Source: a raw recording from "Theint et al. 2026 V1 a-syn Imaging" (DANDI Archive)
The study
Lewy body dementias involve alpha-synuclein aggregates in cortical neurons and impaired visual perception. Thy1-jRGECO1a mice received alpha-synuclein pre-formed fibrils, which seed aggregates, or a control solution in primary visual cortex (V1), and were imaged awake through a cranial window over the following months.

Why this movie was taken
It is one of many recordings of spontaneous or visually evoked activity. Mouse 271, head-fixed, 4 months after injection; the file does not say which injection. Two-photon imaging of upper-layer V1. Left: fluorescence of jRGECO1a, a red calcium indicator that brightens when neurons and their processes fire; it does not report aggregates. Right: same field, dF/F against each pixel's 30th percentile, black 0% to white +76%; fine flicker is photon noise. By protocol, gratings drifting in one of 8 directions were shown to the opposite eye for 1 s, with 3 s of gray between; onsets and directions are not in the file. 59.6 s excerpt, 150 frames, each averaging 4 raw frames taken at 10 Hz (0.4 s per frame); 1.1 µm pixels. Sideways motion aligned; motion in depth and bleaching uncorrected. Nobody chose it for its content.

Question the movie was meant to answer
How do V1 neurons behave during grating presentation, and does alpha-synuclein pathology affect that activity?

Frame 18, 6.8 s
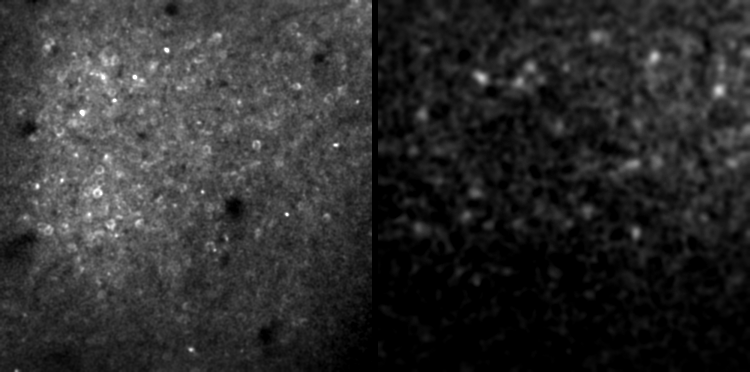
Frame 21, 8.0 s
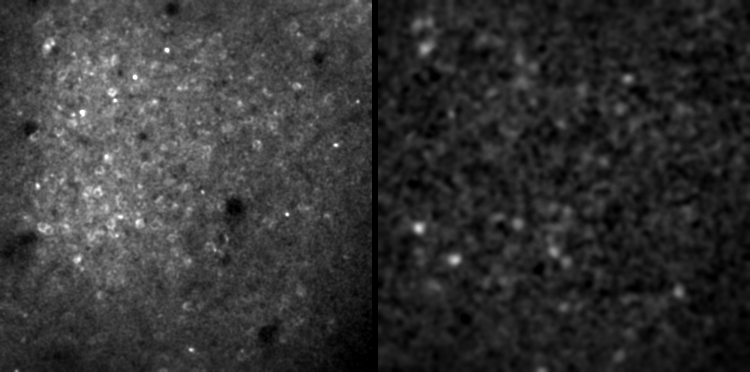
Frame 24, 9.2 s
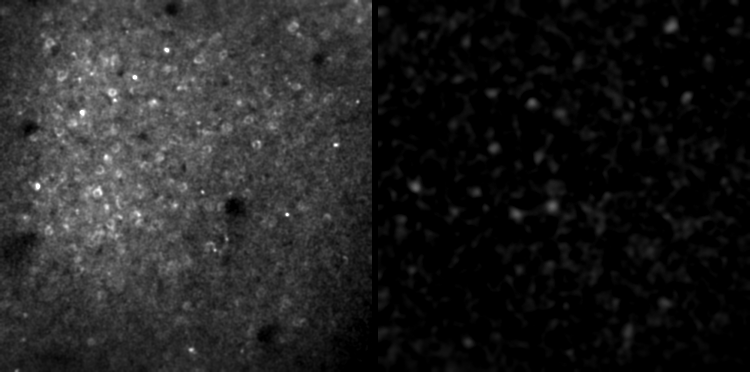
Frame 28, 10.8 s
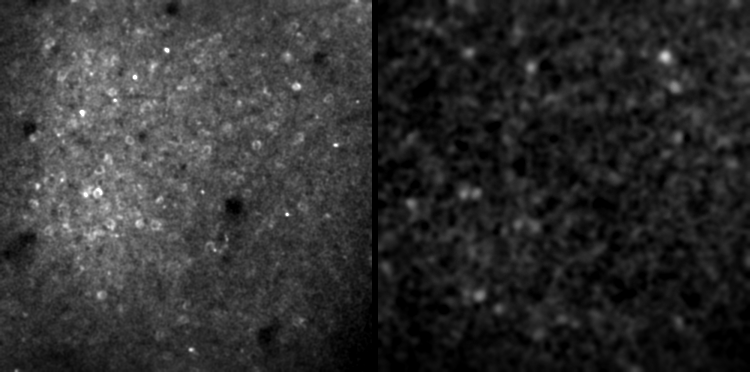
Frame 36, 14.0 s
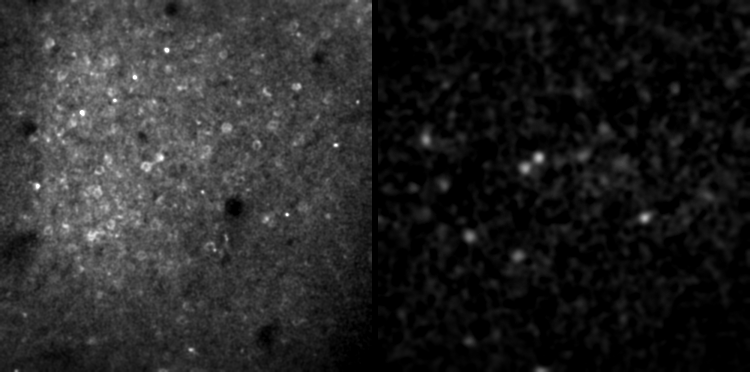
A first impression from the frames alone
Neuropil rises set aside as off-rhythm mostly precede the 4 s peak by about 1.2 s, so each cycle may have two components. The notes treat the rises near 6.8, 10.4-10.8, 14.8, 22.0, 30.0, 50.8 and 55.2 s as arousal, movement or spontaneous input. Measured against the 4 s marks, they all fall at about 2.0-3.2 s of the cycle. Five of them are followed 1.2-1.6 s later by the even, on-series peak, with a dip described between them in several cases (7.2, 11.2, 51.6-52.0, 55.6-56.0 s). Gratings last 1 s, so an onset response followed by an offset or later network response would have roughly this spacing. A flinch at grating onset that shifts the plane, followed by the true response, would also fit. Several early rises are uneven (upper-weighted at 6.8, 10.4 and 50.8 s, lower-weighted at 14.8 s), so displacement is a serious rival. If there are two components, the marks are not onset times, and the neuropil-before-soma order would need re-reading. The times come from the frames and notes; the onset/offset interpretation is inference, made after seeing the data.

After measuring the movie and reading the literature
No reliable second response to each grating
The brightness of mouse visual cortex follows the presumed four-second grating cycle in five of five recordings, but the extra rises about a second before the peak come at scattered times and no recording shows them reliably, so a second response to each grating is not established.

The tests this idea needs most cannot be run: stimulus onsets and directions, grating durations, behaviour and depth are not in the file. What follows is a test of timing alone.

The reader noticed that neuropil rises dismissed as off-rhythm seem to come about 1.2 s before each 4 s peak, and asked whether every grating evokes two responses, perhaps onset and offset.

The rhythm is sound. Neuropil repeats near 4 s in 5 of 5 grating movies and in 0 of 1 black-screen movie, from the same mouse. Peak phase in raw frames differs between movies, so no phase can be called onset.

The seven rises are also there, and all five named cycles rise, dip and rise again. But the movie has 16 off-series peaks, and their phases are flat (p=0.78; 0.56-0.78 at five limits). The mean bump (1.7%, p=0.11; 0.056 over two bins), double-peaked cycles (6 against 3.4, p=0.12) and the best of 16 regions (p=0.057) all lean towards the idea without passing, and 0 of 4 other grating movies show it. The five chosen cycles average +3.4% at that lag, the other ten -0.8%. The tests would find a 4% bump in every cycle 83% of the time, but 2%, or 4% in half of cycles, just 38%. A weak or occasional component stays possible.

What the rises are is less clear. The seven named ones look patchier than on-series peaks (p=0.036; frames 18, 38, 139), but all 16 give p=0.067 and the spatial patterns do not differ reliably (p=0.12). They tend to have more active somata, depending on threshold (p=0.018-0.18 for all 16). Cells are not shared with the next peak beyond chance, but on-series peaks do not share cells either, so this says nothing about different populations. Some rises are partly recovery from field-wide dips, whose cause is untested. Ongoing activity is an inference.

Processing: averaging four raw frames leaves 0.4 s steps, so a 1.2 s gap is three samples, and components closer than about 0.8 s would merge. Averaging would not create a double peak by itself. The excerpt holds 15 of about 37 cycles and limits power. Single optical planes leave depth motion possible: puncta argue against it (r=-0.10), while lower structure correlation at early rises (p=0.009) is in its favour or reflects active cells.

Grating-locked neuropil with coherent ongoing changes is known (PMC5519560), and late V1 reactivation after flashes is published (PMC4537103). The source paper could not be opened. The reader's caution that 4 s peaks are not onset times stands.

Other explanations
(a) Onset then offset or late network response, about 12%. For: spacing 1.2-1.6 s is near the 1 s grating; near-threshold p values above; late V1 reactivation exists (PMC4537103). Against: flat phases, 10 of 15 cycles without it on average, 0 of 4 other grating movies. The soma results neither support nor exclude it.
(b) Depth shift or flinch, about 13%. Not testable properly: no z-stack and no known depth shift to calibrate with. Against: contrast of 40 puncta chosen by brightness does not follow neuropil (r=-0.10) and has mixed signs at early rises; residual sideways shift |r| at most 0.23. For: structure correlation is lower at early rises (0.803, p=0.009), about the size of a 0.5 px synthetic shift (0.805); active somata could also do this.
(c) Light leak, laser power or gain, under 5%. A uniform additive leak should give about twice the relative change in vessels (129 against 271 units); the slope is 0.90. Gain should move puncta equally; slope 0.21, though those puncta were picked for low variability.
(d) Selection of cycles by eye: contributes, as the 5 chosen and 10 other cycles differ, but that comparison is circular and cannot show it is the whole cause.

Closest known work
PMC5519560 (opened, passages) is nearest to what remains: L2/3 neuropil in mouse V1 responds to moving gratings more reliably than cells, with stimulus-independent changes coherent over at least 200 µm. Same: grating-locked neuropil plus ongoing changes. Differs: 600 ms gratings, OGB/GCaMP6s, known onsets. Left as new: nothing that I would claim.
PMC4537103 (opened, passages): awake mouse V1 shows early activation and then a late reactivation lasting about 2 s after a brief grating flash. Same: a two-component V1 response. Differs: 0.05 s flashes, with flash duration critical; patch clamp and Fura-2 in cells, not neuropil after 1 s drifting gratings.
PMC8057817 (not opened, abstract opening only): OFF responses in auditory cortex, an analogy.

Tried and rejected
My own claim in the first draft that different cells carry the two peaks: withdrawn, overlap is at chance and as low between on-series peaks. My claim that the rises are distinctly patchy: weakened. Aligning all movies to raw frame 0: fundamental peak phases differ (3.46, 3.95, 0.54, 3.77, 3.39 s), so grating onset cannot be recovered. Second-harmonic power: 2.15 against 14.5 at 4 s in the main movie; 7.8 in mouse 973, whose average has one narrow peak. Active-soma count as onset marker: no 4 s power in the main movie (1.79), though 13.5 in the same mouse at 6 months. First puncta test was biased to stable spots and was repeated on brightness alone. First displacement script failed.

